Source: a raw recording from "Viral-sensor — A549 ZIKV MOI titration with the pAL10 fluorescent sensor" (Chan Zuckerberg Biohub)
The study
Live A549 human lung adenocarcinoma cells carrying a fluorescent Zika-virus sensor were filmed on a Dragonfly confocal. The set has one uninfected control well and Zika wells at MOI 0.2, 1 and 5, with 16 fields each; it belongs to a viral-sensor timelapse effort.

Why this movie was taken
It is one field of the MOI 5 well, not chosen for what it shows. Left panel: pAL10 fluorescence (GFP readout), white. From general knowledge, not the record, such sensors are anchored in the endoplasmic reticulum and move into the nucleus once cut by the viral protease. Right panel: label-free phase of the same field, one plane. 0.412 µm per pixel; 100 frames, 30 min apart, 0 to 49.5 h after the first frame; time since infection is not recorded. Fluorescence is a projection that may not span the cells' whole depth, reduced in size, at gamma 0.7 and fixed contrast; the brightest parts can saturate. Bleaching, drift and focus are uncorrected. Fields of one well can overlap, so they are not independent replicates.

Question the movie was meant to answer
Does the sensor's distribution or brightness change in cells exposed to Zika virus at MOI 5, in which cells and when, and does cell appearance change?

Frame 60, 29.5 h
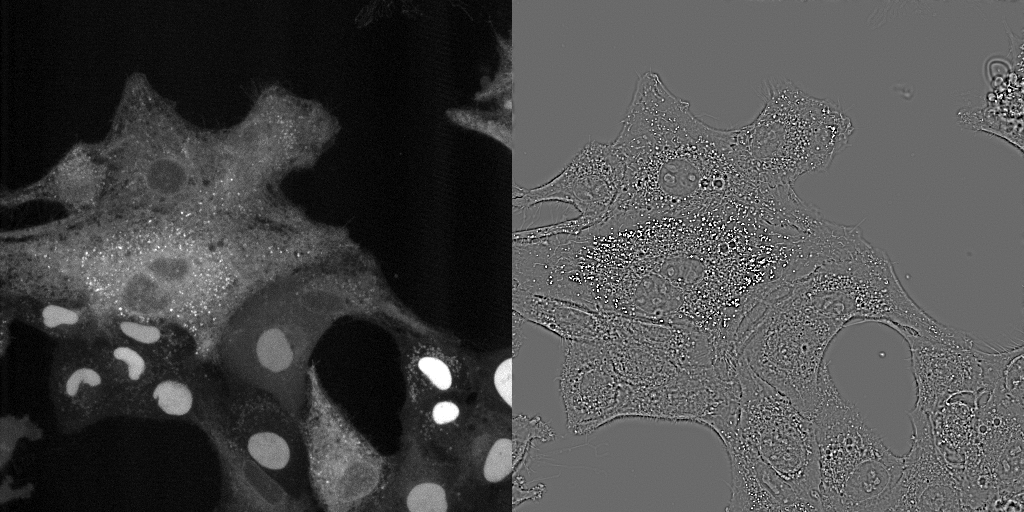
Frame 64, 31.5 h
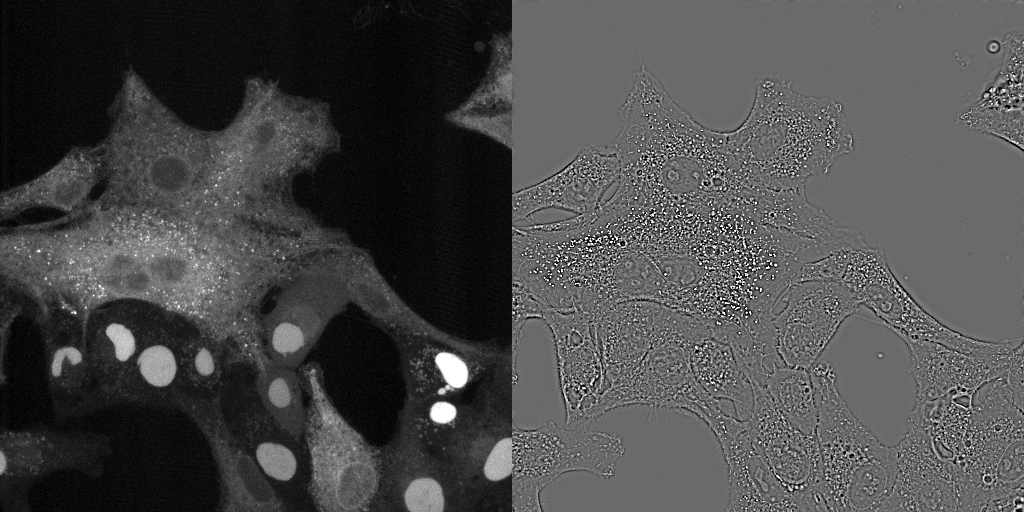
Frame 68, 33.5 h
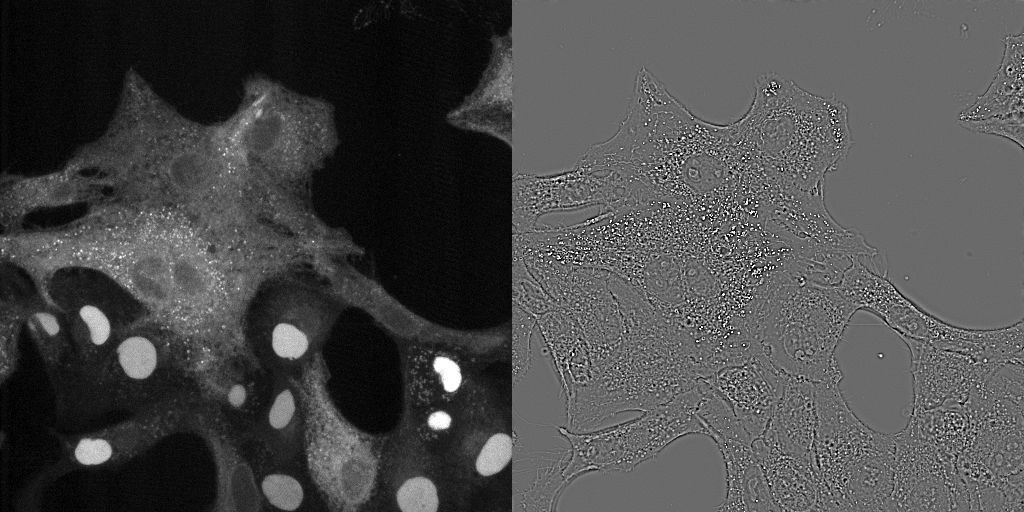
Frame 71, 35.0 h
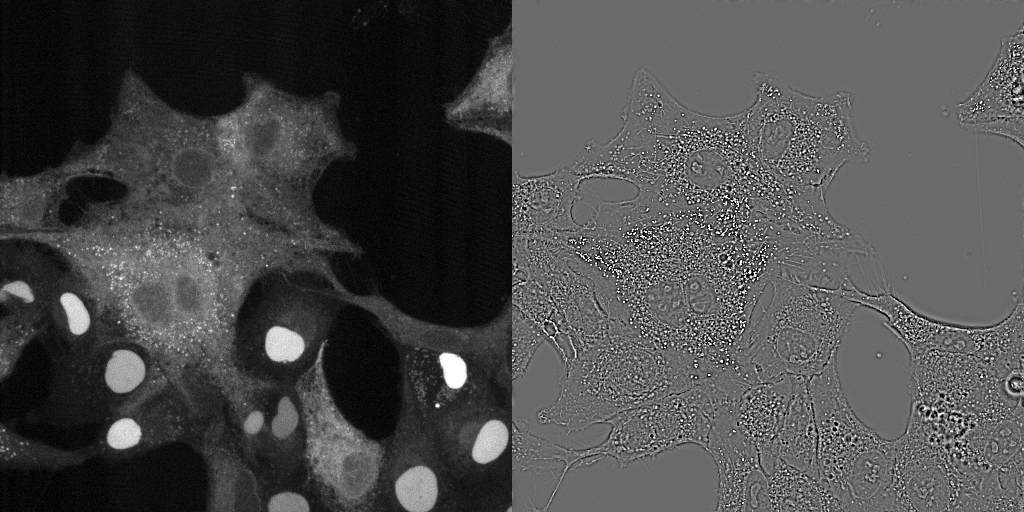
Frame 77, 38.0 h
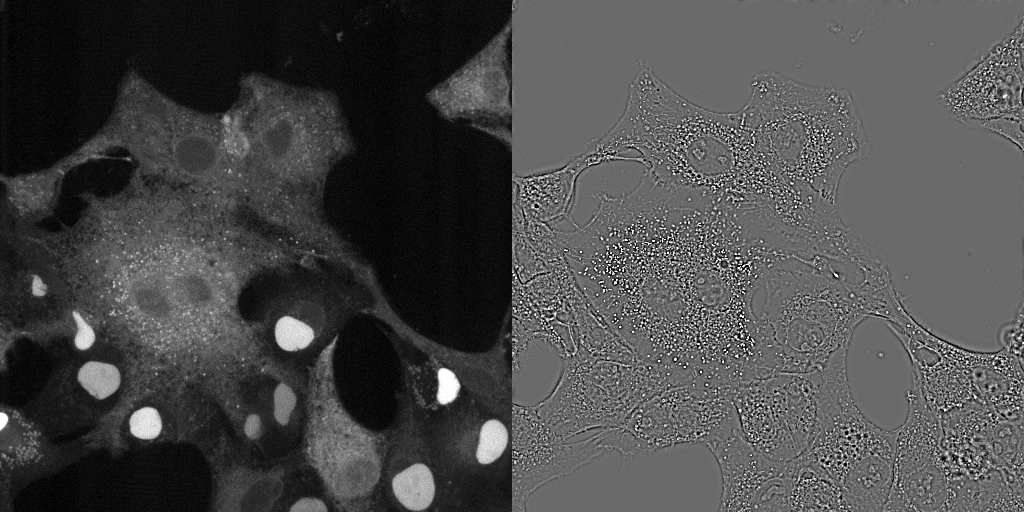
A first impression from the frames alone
Sister nuclei diverge in sensor level after sharing one cleaved pool. Frames: at 30 h cleaved sensor fills the mitotic cell evenly. At 31 to 31.5 h both daughter nuclei refill. From 32.5 h they diverge: the upper nucleus becomes larger and much brighter through 36.5 h, while the lower one stays small, elongated and clearly dimmer to about 39.5 h and probably to the end. The notes describe the refilling but not this split. Knowledge: mixing in mitosis should give sisters a similar starting concentration. Inference: the upper sister may have inherited more cytoplasm, ER or viral replication membranes and kept making and cutting sensor, while the lower one stopped expression, cleavage or import. Division may thus create unequal infection states from one infected cell.

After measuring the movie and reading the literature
Sister nucleus loses sensor; other sister gains it
In one dividing cell whose virus sensor had switched on, the smaller daughter's nucleus held about half as much sensor signal as its sister's from the start, then lost about half of it within 30 minutes while the sister's nucleus brightened; whether the nucleus leaked or merely moved partly out of the imaged depth could not be tested.

The cause of this event cannot be settled from the archive's movies. Full-depth stacks, an envelope or midbody marker, staining for infection and faster frames are all missing. What follows concerns one pair of sisters among five switched divisions measured.

The first reader saw two daughters of a sensor-switched A549 cell end with very different nuclear signal and proposed unequal infection states. The unequal sisters are real; the timing differs. The mother's nuclear boundary dissolves at 29.5-30 h, two rounded daughters appear by 30.5 h, and both nuclei refill from 31 h. The rounded daughters have nearly the same mean sensor level but different footprints, 253 and 186 µm2. From 31.5 to 34 h the integrated nuclear ratio stays at 2.0-2.2 while both nuclei about double. That fits one mixed pool shared between a larger and a smaller daughter. Persistence of mass asymmetry is known in cultured lines (PMC4274116). The fit is imperfect: whole-cell ratios read 1.4, 2.8 and 2.1 in successive frames, and the nuclear mean ratio drifts from 1.30 to 1.53.

The strong contrast comes from a second event. Between 34.0 and 34.5 h the lower nucleus loses half its signal with its area kept, while the upper rises; reference nuclei fall 3-12%. It is the only non-mitotic drop of that size in 2069 nucleus-frame pairs from four MOI 5 movies; the mother's mitosis is the positive control. The upper step is in the top 0.4% of its peers, though only three other nuclei normalise that frame.

I favour a nuclear-envelope rupture at 48%. The nucleus had elongated, nearby cytoplasm brightened briefly, and the signal partly refilled. Against it, almost all the lost signal is missing from the cell's outline. The projection could have produced this: it loses signal when these cells change shape (147, 82 and 212 in successive frames), so a nucleus moving partly out of depth stays at 35%. That would not explain the upper nucleus rising.

The most novel reading, 18%, is that leaked sensor crossed a persisting bridge to the sister. Loss and gain match at the step (-30 and +36, frames 68-70) but not over longer windows (-22 and +48).

Elsewhere, 1 of 4 other switched divisions began with a roughly two-fold split, three ended near parity (two of these saturated), and none showed a step. Control and MOI 0.2 movies offer no matching division. No paper comes with the record. The nearest reporter study, PMC5850402, names mitosis only as future use in the passages read.

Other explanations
(a) Lower nucleus partly leaves the imaged depth at frame 70: 35%. For: missing whole-cell signal; crowding by a granular neighbour; the projection clearly loses signal, since mother and daughters total 147, 82 and 212 at frames 61, 62 and 63. Against: area kept, small cytoplasmic rise, and it does not explain the upper nucleus rising in the same frame.

(b) Leak plus uptake by the upper sister through a persisting bridge: 18%, see novel case (a subset of rupture).

(c) Unequal inheritance of ER or replication membranes giving different infection states (first reader): 10%. The upper daughter did get the larger cell, so that part of the idea holds. Against: both nuclei gain at the same relative rate from frame 64 to 69, and the later change is a step. Infection state itself is untested.

(d) Global focus, bleaching, display or saturation: under 3%; references change by only -3 to -12% and neither sister saturates.

(e) Fusion or sharing with the granular neighbour: about 4%; its nucleus does not rise (integrated 30.8, 21.9, 31.0 at frames 69-71).

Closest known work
PMC5850402 (opened, passages read): nearest known. ER-anchored ZIKV-NLS-GFP reporter in A549 and Huh7, nuclear on NS2B-NS3 cleavage, filmed live. Same kind of sensor and the same cell line; the passages read name mitosis only as a future use and show no sister-cell comparison.

PMC4274116 (opened, passages read): mass asymmetry present at furrow formation persists through cytokinesis in cultured mammalian lines; it cites 8-10% average asymmetry from earlier work. Same principle as part 1; no virus or sensor, and a two-fold split is far above that average.

PMC11123513, PMC9617480 (not opened, abstract openings only): interphase nuclear-envelope rupture and repair, the known kind for the step. PMC9640912 (not opened): protease-dependent reporter in dengue infection.

Left as new: one coincident loss and gain of cleaved sensor between sister nuclei. Searches in checks showed nothing like it, but they match only titles and abstracts.

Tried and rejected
Gradual divergence of integrated signal: rejected, ratio flat from frame 64 to 69, although the mean ratio drifts. Bleaching, global focus, saturation: rejected by reference nuclei and pixel values; reference r4 was tracked badly before frame 69. Transfer to the granular neighbour: no gain. Automatic division search gave mostly false hits, so divisions were checked by eye and may be incomplete. Main movie's first division discarded after about frame 49 because masks merge. Step search in four MOI 5 movies: no second non-mitotic example. Target rows cut off in a check were repeated in a check. No further test was run for this revision: the call budget was spent.

